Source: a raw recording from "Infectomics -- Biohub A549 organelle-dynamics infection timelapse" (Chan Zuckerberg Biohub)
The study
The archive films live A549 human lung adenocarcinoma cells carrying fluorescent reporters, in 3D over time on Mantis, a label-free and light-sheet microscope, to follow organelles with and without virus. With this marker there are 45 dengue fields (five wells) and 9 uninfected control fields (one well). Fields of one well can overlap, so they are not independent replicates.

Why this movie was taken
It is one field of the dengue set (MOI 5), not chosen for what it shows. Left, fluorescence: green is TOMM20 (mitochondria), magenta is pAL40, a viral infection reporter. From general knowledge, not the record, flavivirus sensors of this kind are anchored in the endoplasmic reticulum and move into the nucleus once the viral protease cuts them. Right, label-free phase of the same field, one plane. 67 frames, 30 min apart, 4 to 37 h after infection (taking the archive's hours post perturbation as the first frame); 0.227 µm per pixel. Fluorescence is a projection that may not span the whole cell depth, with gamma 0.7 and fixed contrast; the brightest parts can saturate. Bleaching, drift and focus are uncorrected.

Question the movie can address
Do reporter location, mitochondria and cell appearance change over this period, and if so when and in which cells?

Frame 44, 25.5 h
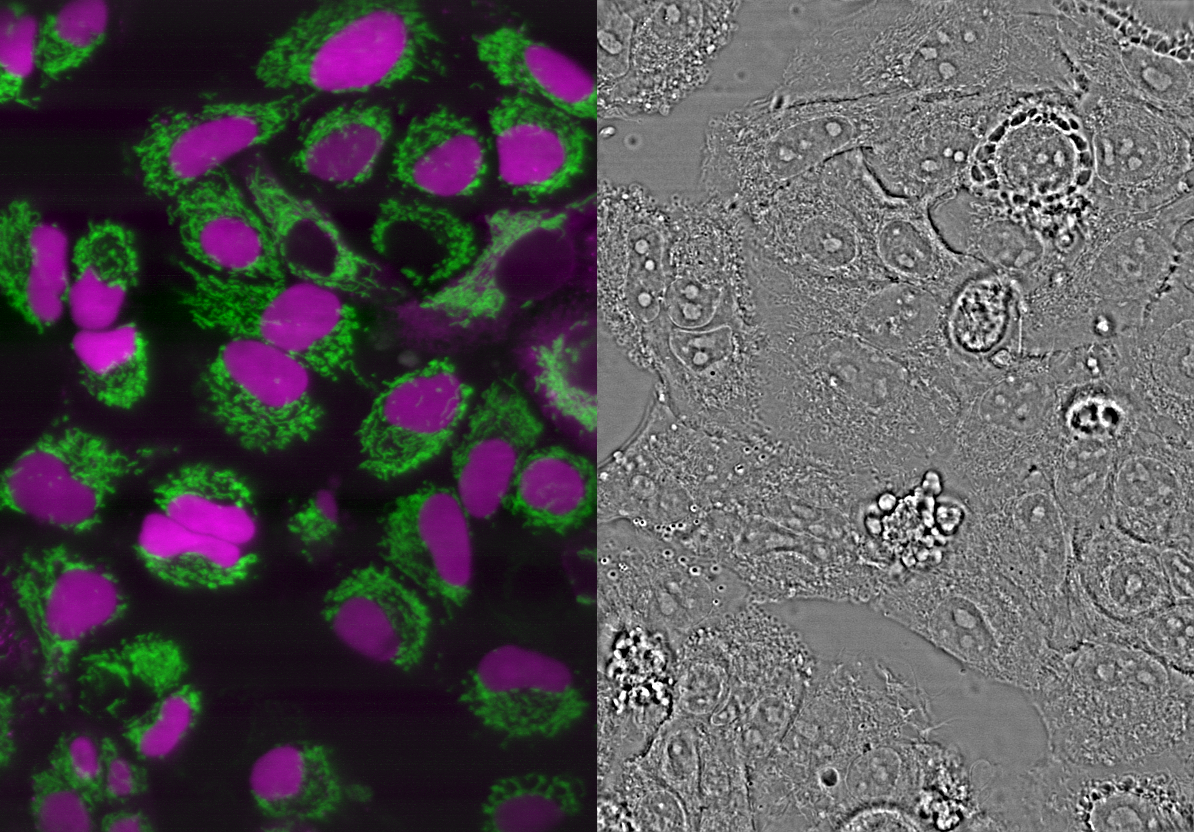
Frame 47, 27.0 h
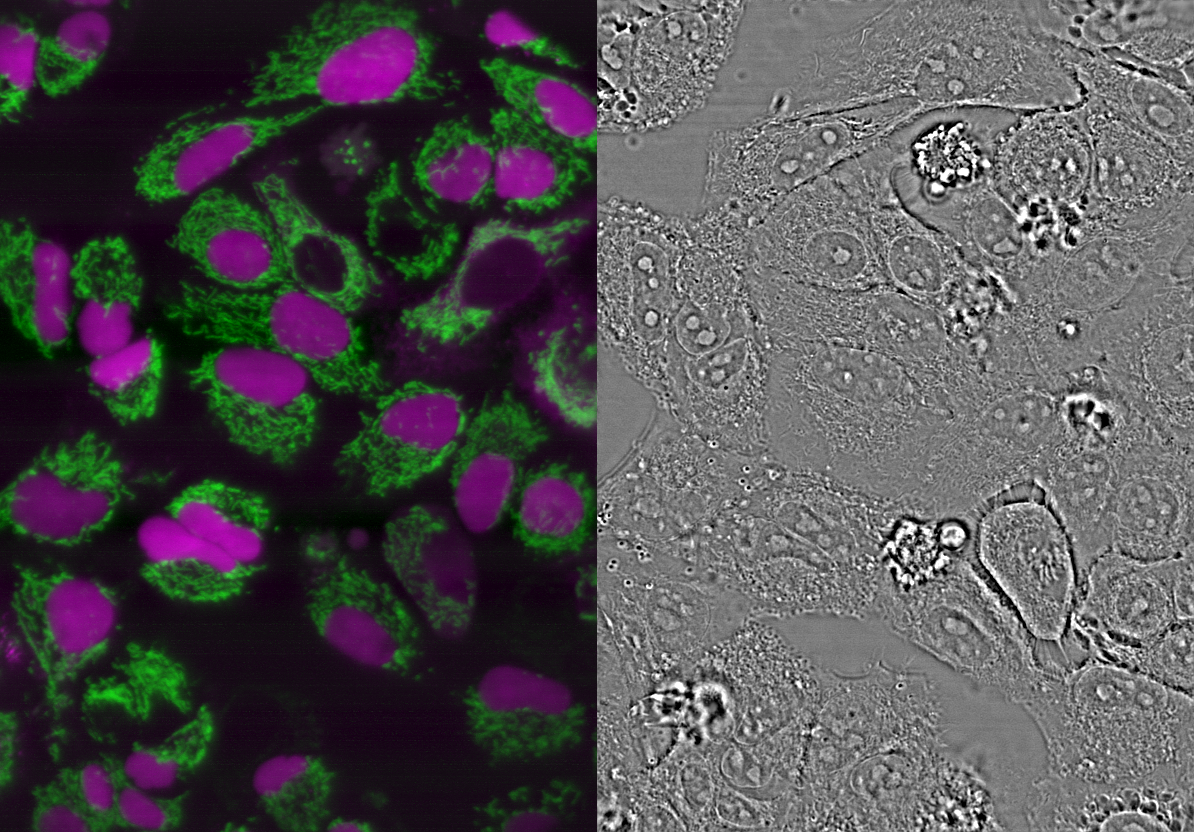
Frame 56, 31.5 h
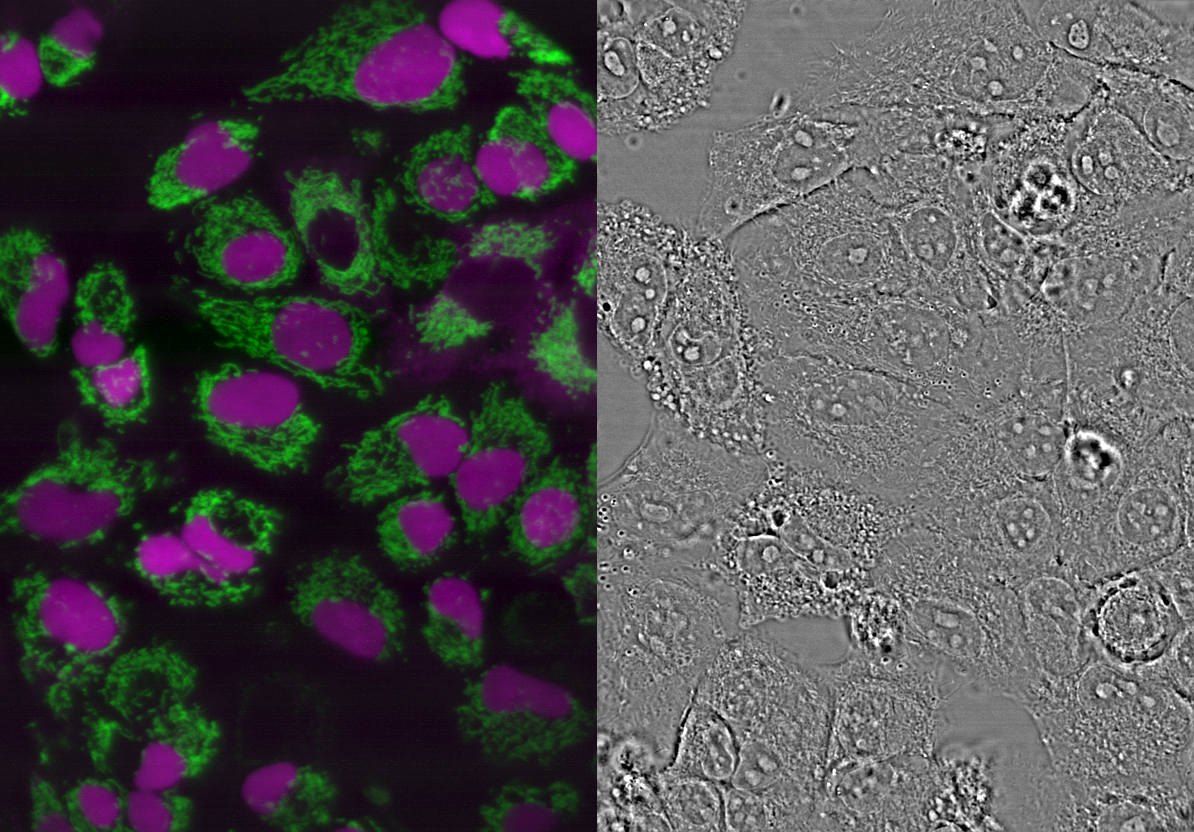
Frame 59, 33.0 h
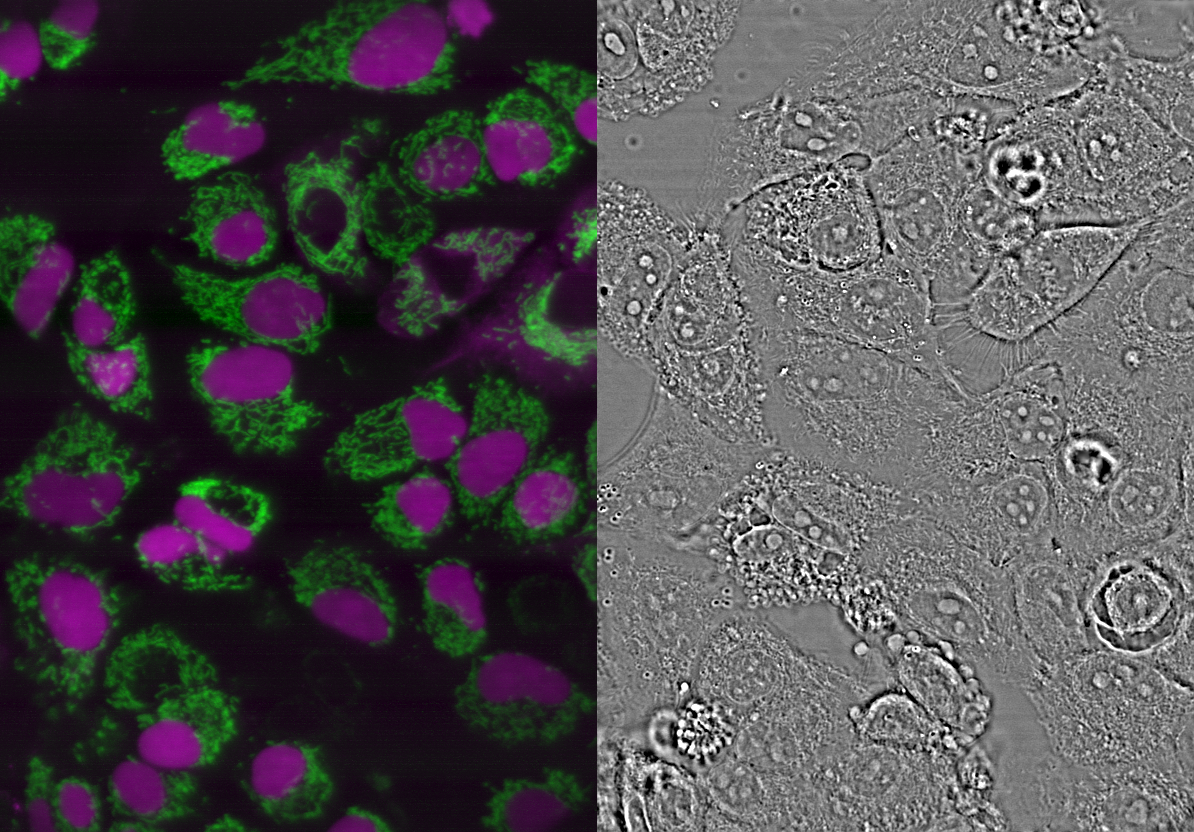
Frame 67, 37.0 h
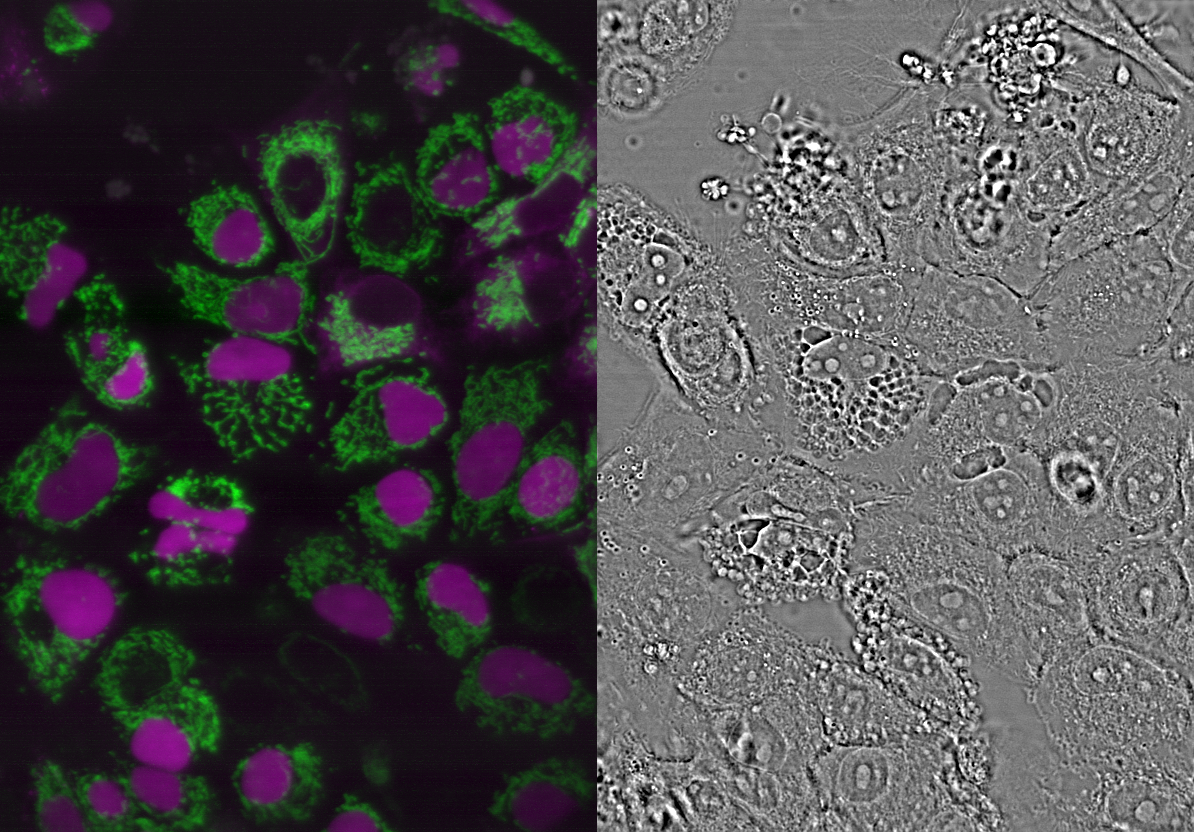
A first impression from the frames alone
Rapid honeycomb vacuolation with mitochondria kept as threads and nuclear reporter retained. Seen: between about 34 and 37 h this cell turns from flat with a mitochondrial network into a honeycomb in phase. TOMM20 resolves into short, branched strands between the vacuoles and the nucleus flattens at one side, yet pAL40 stays inside and the cell neither rounds nor blebs. This differs from the abrupt collapses elsewhere, which happen within about 30 minutes. Known: paraptosis-like ER swelling, methuosis from macropinosomes and PIKfyve-type endosome swelling can all give this picture. Inference: the layer may contain two outcomes, apoptotic contraction and vacuolation. According to the notes, another dengue well has similar cells and two uninfected fields do not.

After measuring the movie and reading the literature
Dengue-infected cells can vacuolate, then recover
Late in dengue infection some human lung cells fill with watery bubbles within about two hours; of eight such cells followed, four lost the bubbles again within hours, one broke up and three had not resolved when filming ended.

Not testable here, and so first: what swells, whether the virus causes it, and whether cells live on afterwards. There is no compartment marker or viability probe, the controls come from one well, and filming stops at 37 h.

Late in the movie a flat cell with reporter in its nucleus does change as described. Smooth until 34.5 h, it becomes granular at 35.0 h and a packed honeycomb by 36-37 h, filling 9% of the surrounding annulus by a strict detector against about 1% or less before. The nucleus shrinks in outline from 199 to 155 µm2 and keeps pAL40. Mitochondria look like short branched strands; length per piece agrees, but free ends and gap size only partly or not at all, and clean exclusion from the vacuoles is not shown. There is no rounding or blebbing. The named neighbour shows edge bays and a near-normal network, and is not a second honeycomb; a cell at the left border is.

The first reader proposed vacuolation as a second outcome beside contraction. Across three dengue wells I followed eight clearly vacuolated cells or pairs, chosen by eye. Four of eight lost their vacuoles, one of eight blebbed, and three were unresolved, including the target. Among the four packed honeycombs the score is one recovered, one blebbed, two unresolved. Vacuolation is therefore not always an immediate route to death, but neither is it shown to be harmless: one recovered A4 cell looks thickened later.

Only the B4 right cell was measured in both channels. As its vacuoles cleared, mitochondrial pieces lengthened, the nucleus enlarged from 190 to 252 µm2 and the phase-TOMM20 correlation fell from 0.28 to 0.07. It entered from the frame edge, so a return to its own baseline cannot be claimed. The other three recoveries rest on one phase plane, where cell movement through focus could contribute. Fluorescence is a gamma-adjusted projection; no averaging was applied by me.

Three uninfected fields show no such cell in sampled frames and no detector hit in any frame. The detector misses small episodes, and many dengue hits are other objects; all B2 hits are one reporter-negative cell with lasting vacuoles, which also speaks against a strict reporter link.

The record has no paper. The nearest paper opened, a review, already lists dengue vacuoles, presumably from ER, and transient vacuoles for SV40; Zika vacuolation is called paraptosis-like. What may be new is reversal followed in single cells of dengue wells. The main Zika paper could not be read. Next: ER and endosome labels, dextran, a death probe, more control wells, longer filming.

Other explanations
Early ordinary apoptosis: against, 4 of 8 lost vacuoles without collapse in the frames seen; for, 1 of 8 blebbed, and the A4 cup-nucleus cell looks thickened later (frames 60-67), so delayed death is open. About 15%.
Terminal paraptosis-like death: ER swelling remains possible; 1 of 4 packed honeycombs recovering argues against obligatory commitment. About 15% for the target, whose outcome is unknown.
Methuosis or PIKfyve-type endosome swelling: shape fits; cannot be separated from ER here.
Light or culture stress: not seen in 0 of 3 uninfected fields, but one well, sampled by eye, with a detector that misses small episodes. About 15%.
Focus, single-plane phase or projection: could mimic disappearance in the three recoveries judged in phase alone; unlikely for the target and B4 right cell, where light-sheet TOMM20 changes alongside. Under 5% for those two.
Lipid droplets: unlikely, they are bright in phase and these are dark.
Response to a dying neighbour: B4 pair enlarges as an adjacent cell collapses at frame 49, but small vacuoles precede it at 48; one case, untested.

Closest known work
Nearest opened: PMC5342458, review: dengue and West Nile induce vacuoles presumably from ER, mechanism unknown; transient and irreversible vacuolization are distinguished, with a transient primary wave for SV40. Same: dengue vacuolation. Left as new: loss of vacuoles followed in single cells of dengue wells.
PMC7508361 (opened, passages): Zika in myoblasts, caspase-independent, strong vacuolization called paraptosis-like. Differs: virus, cell type, framed as death.
PMC9640912 (opened, word search only): live protease-cleaved DENV reporter with ER; no match for 'vacuol', 'transient', 'cell death', 'dilat'.
PMC5470047, Monel 2017 (tried, not available; title): Zika vacuolization and paraptosis-like death; probably closest, unread, may already show reversal or dengue.
Abstract only: PMC11581322, transient vacuolization from BK polyomavirus entry, early wave from 3 hpi at MOI 100-1000; PMC10803372, drug-induced reversible vacuolation; PMC8121593, dengue exposure vacuolates blood monocytes.

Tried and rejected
Small-dark-blob density: hits at corners and debris, also in uninfected fields (up to 0.15). Large-blob clustering: cleaner, but most A4 hits are not the target. Automatic track of the A4 neighbour: changed object. Clean exclusion of TOMM20 from vacuoles and wider mitochondrial gaps: not supported. Nuclear and mitochondrial return to baseline in the B4 cell: withdrawn, no whole baseline. Every vacuolated cell being reporter-positive: contradicted by a B2 cell without visible reporter whose round dark vacuoles grew from about frame 50 to 67; infection status unknown. Reporter was inspected closely only in the A4 target and B4 right cell among those recovering or honeycombed; the B2 right-side and B4 left-edge cells were seen closely in phase alone. Left out as ambiguous: B4 lower cell with large bays, frames 36-52; B4 upper cell, frames 53-58; B2 lower cell, frames 48-53. Folder other7, on disk but not opened through the tool, was not used.

